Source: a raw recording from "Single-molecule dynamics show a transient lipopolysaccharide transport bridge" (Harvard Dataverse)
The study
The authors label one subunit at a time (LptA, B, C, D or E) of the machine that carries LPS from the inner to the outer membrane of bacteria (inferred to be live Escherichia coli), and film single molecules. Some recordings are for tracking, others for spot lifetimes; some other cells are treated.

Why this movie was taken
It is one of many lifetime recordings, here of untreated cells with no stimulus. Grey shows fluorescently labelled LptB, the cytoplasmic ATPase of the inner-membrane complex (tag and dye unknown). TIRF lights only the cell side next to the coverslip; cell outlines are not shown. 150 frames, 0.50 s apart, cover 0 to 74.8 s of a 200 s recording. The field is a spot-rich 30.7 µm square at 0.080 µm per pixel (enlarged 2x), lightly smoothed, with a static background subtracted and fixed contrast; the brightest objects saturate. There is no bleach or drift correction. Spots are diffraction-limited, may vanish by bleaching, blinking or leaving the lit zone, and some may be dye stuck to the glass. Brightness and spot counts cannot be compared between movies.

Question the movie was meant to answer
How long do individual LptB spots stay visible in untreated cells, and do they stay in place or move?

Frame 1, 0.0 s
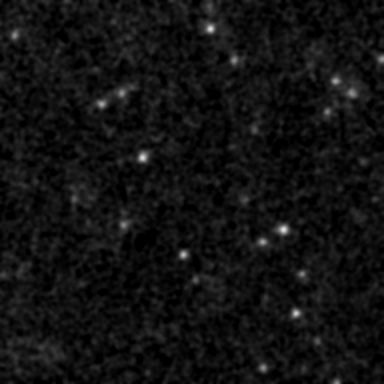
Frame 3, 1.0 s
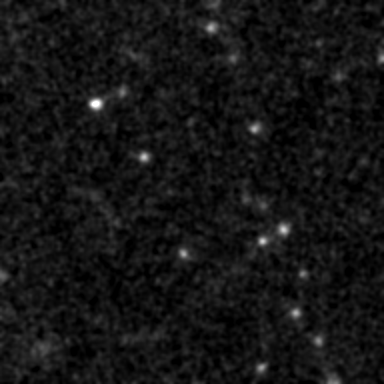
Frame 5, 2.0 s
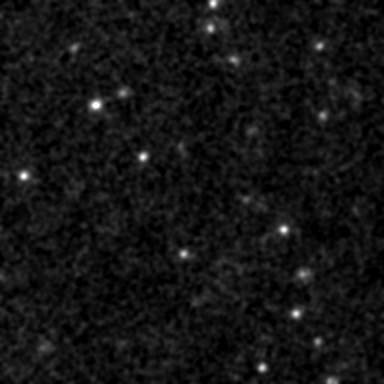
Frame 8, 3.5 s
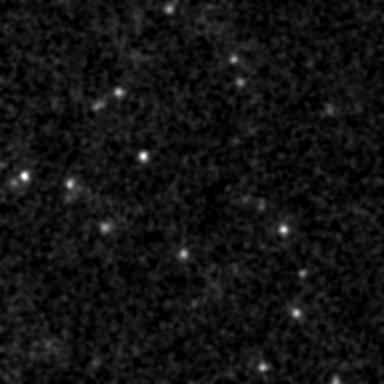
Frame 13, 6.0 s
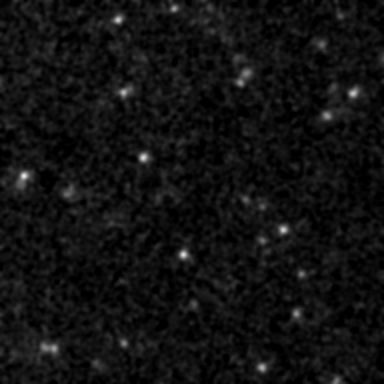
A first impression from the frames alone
Two LptB sites lit at the start are reoccupied several times over the whole movie. Seen: the first site holds a compact LptB at 0 to 2.0 s, again at 23.1 to 34.1 s, at 59.7 and 62.8 s, and faintly at 74.8 s, by eye within about 0.1 to 0.2 µm. The second site is lit at 0 to 4.0 s, 16.1 to 17.1 s and 29.6 to about 35 s. The sampled frames between show only haze or nothing compact there. The earlier notes report one such recurrence elsewhere; here there are several separate epochs per site. Inference: a fixed outer-membrane dock (LptD/E carrying LptA) may capture LptB complexes in turn, so the site outlives each visible LptB. The main rival is one anchored complex whose dye has long dark states. Repeated mobile haze around the first site favours separate visits, but weakly.

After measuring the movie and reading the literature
Transport protein seen three times at one spot
In 1 of 118 small membrane regions examined in four recordings, a labelled piece of the lipopolysaccharide export machine was seen three times at the same place to within about 60 nm, but chance alone would allow at least that many such cases, so a lasting docking site is not shown.

First, what is missing. A dock needs LptD imaged with LptB, dark times of the same dye in fixed cells, and the whole 200 s. None could be run. The tests that could be run mostly came out against it.

LptB belongs to the inner-membrane part of the lipopolysaccharide exporter and is expected to stop when linked to an outer-membrane partner (established model). The reader saw two places reoccupied several times. At the first, three of five epochs (0-2, 21.5-35.5 and 58-60 s) coincide: the first two within 22 nm, the third within roughly 60 nm after drift. The fourth is 0.2 um off and the fifth is one frame. At the second, the two long epochs are 0.23 um apart, about ten fitting errors, among other stops spread over a micrometre. It is a busy patch, not one site.

Is three visits to a place unusual? Of 118 haze-rich regions in four LptB movies, this is the only one (0 of 105 in the other three). Resampling mobile positions predicts up to about 6 such regions, and gives 0.13 for this region itself. Single returns in the other LptB movies are 16 against 13.9 expected. The main movie has 9 against 1.6, but 6 come from the cell that prompted the finding. A ring comparison gives a modest excess, 16 against 6.8, so a weak preference for old places is not excluded.

Are they separate visits? At site 1 a displaced spot follows the first epoch, a broadened spot precedes the second, and a doubled intensity is followed by two separate spots. That suggests exchange at one of its two gaps. It is an inference: a second molecule could be the moving one. Across returning sites, motion at exits did not beat mid-episode controls outside the main movie (4 vs 5 of 11, 0 vs 0 of 5, LptC 5 vs 4 of 13). The second gap has no motion at its start and may be blinking; returns after dark gaps outside the haze-rich regions show that blinking or resticking occurs here.

Cropping to spot-rich fields raises the chance of coincidence, and smoothing may merge close stops; neither makes the on-off epochs.

I commit to stop-and-go LptB with coincidence or local geometry (62%); blinking 16%, dock 11%, same-molecule rebinding 8%, artefact 3%. The source title already states transience, but the paper could not be opened. The nearest opened paper, PMC12498426, calls these interactions transient but has no live positions. What is left as new is one recurring site, not above chance.

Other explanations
1. Durable dock (LptD/E with LptA) capturing LptB in turn: about 11%. For: three epochs within about 60 nm. Against: site 2 fails, 0 of 105 regions in other LptB movies, site 1 within chance. No LptD channel.

2. One anchored complex with a blinking dye: about 16%. For: equal amplitudes 153, 158, 176, which any single dye would also give; the second epoch vanishes on the spot at 35.5-36 s; a fixed bright spot shows 0.5-1.5 s dips; spots outside haze-rich regions return after at least 2 s dark more than expected in three movies, 13 vs 4.1, 13 vs 7.0, 7 vs 3.2 (repeated dye sticking would also do this). Against: the displaced spot at 2.5 s and broadened spot at 21.5 s, which could be a second molecule. A fixed-cell control was not available.

3. The same molecule leaving and rebinding: about 8%; inseparable from 1 here, tracks are lost.

4. Drift, processing or glass-stuck dye: about 3%.

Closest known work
PMC10842706 (source, not opened; title only): transient bridge; site reuse unchecked.
PMC12498426 (nearest opened; passages): cites the source and calls the beta-jellyroll interactions that form the bridge transient. Same: transient coupling. Differs: in vitro NMR, no live positions. Left as new: one LptB site with three visits, not above chance.
PMC10794137 (passages): bridge architecture and antibiotic; no site reuse in the passages.
PMC12738788 (passages): LptB2FG structures; no tracking in the passages.
PMC13742822 (abstract-length text): structure of the transporter-bridge junction.
PMC8727689 (abstract only): Lpt stability on degradation.
PMC8751993 (abstract only): nearly immobile outer-membrane lipoprotein Pal; different system.
No paper on repeated capture of LptB at one place was found.

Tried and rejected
Return counts without a dark-gap check (12 vs 2.3, 2 vs 3.1, 52 vs 21.5, 18 vs 9.3 in LptB; 16 vs 5.4 LptA; 78 vs 24.7 LptC) and the pair-correlation peak in all six movies were rejected: they largely count still-lit spots detected intermittently; four dark frames cut them to 9, 0, 11, 5, 0 and 13. Motion around returns, hoped to separate visits from blinking, did not beat its control outside the main movie. LptA is weak as a test (34 pairs, expected 0.4-1.7). Regions are defined by mobile detections, not outlines, so the off-cell class may include faint cells. Processing: crops were picked as spot-rich, which raises visit density and coincidences; only the first 75 of 200 s is kept, so later returns are unseen; smoothing and twofold enlargement limit separation of neighbours to about 0.3-0.5 um and could merge close stops; static background subtraction cannot create on-off epochs. No averaging over time or depth in the movie itself.

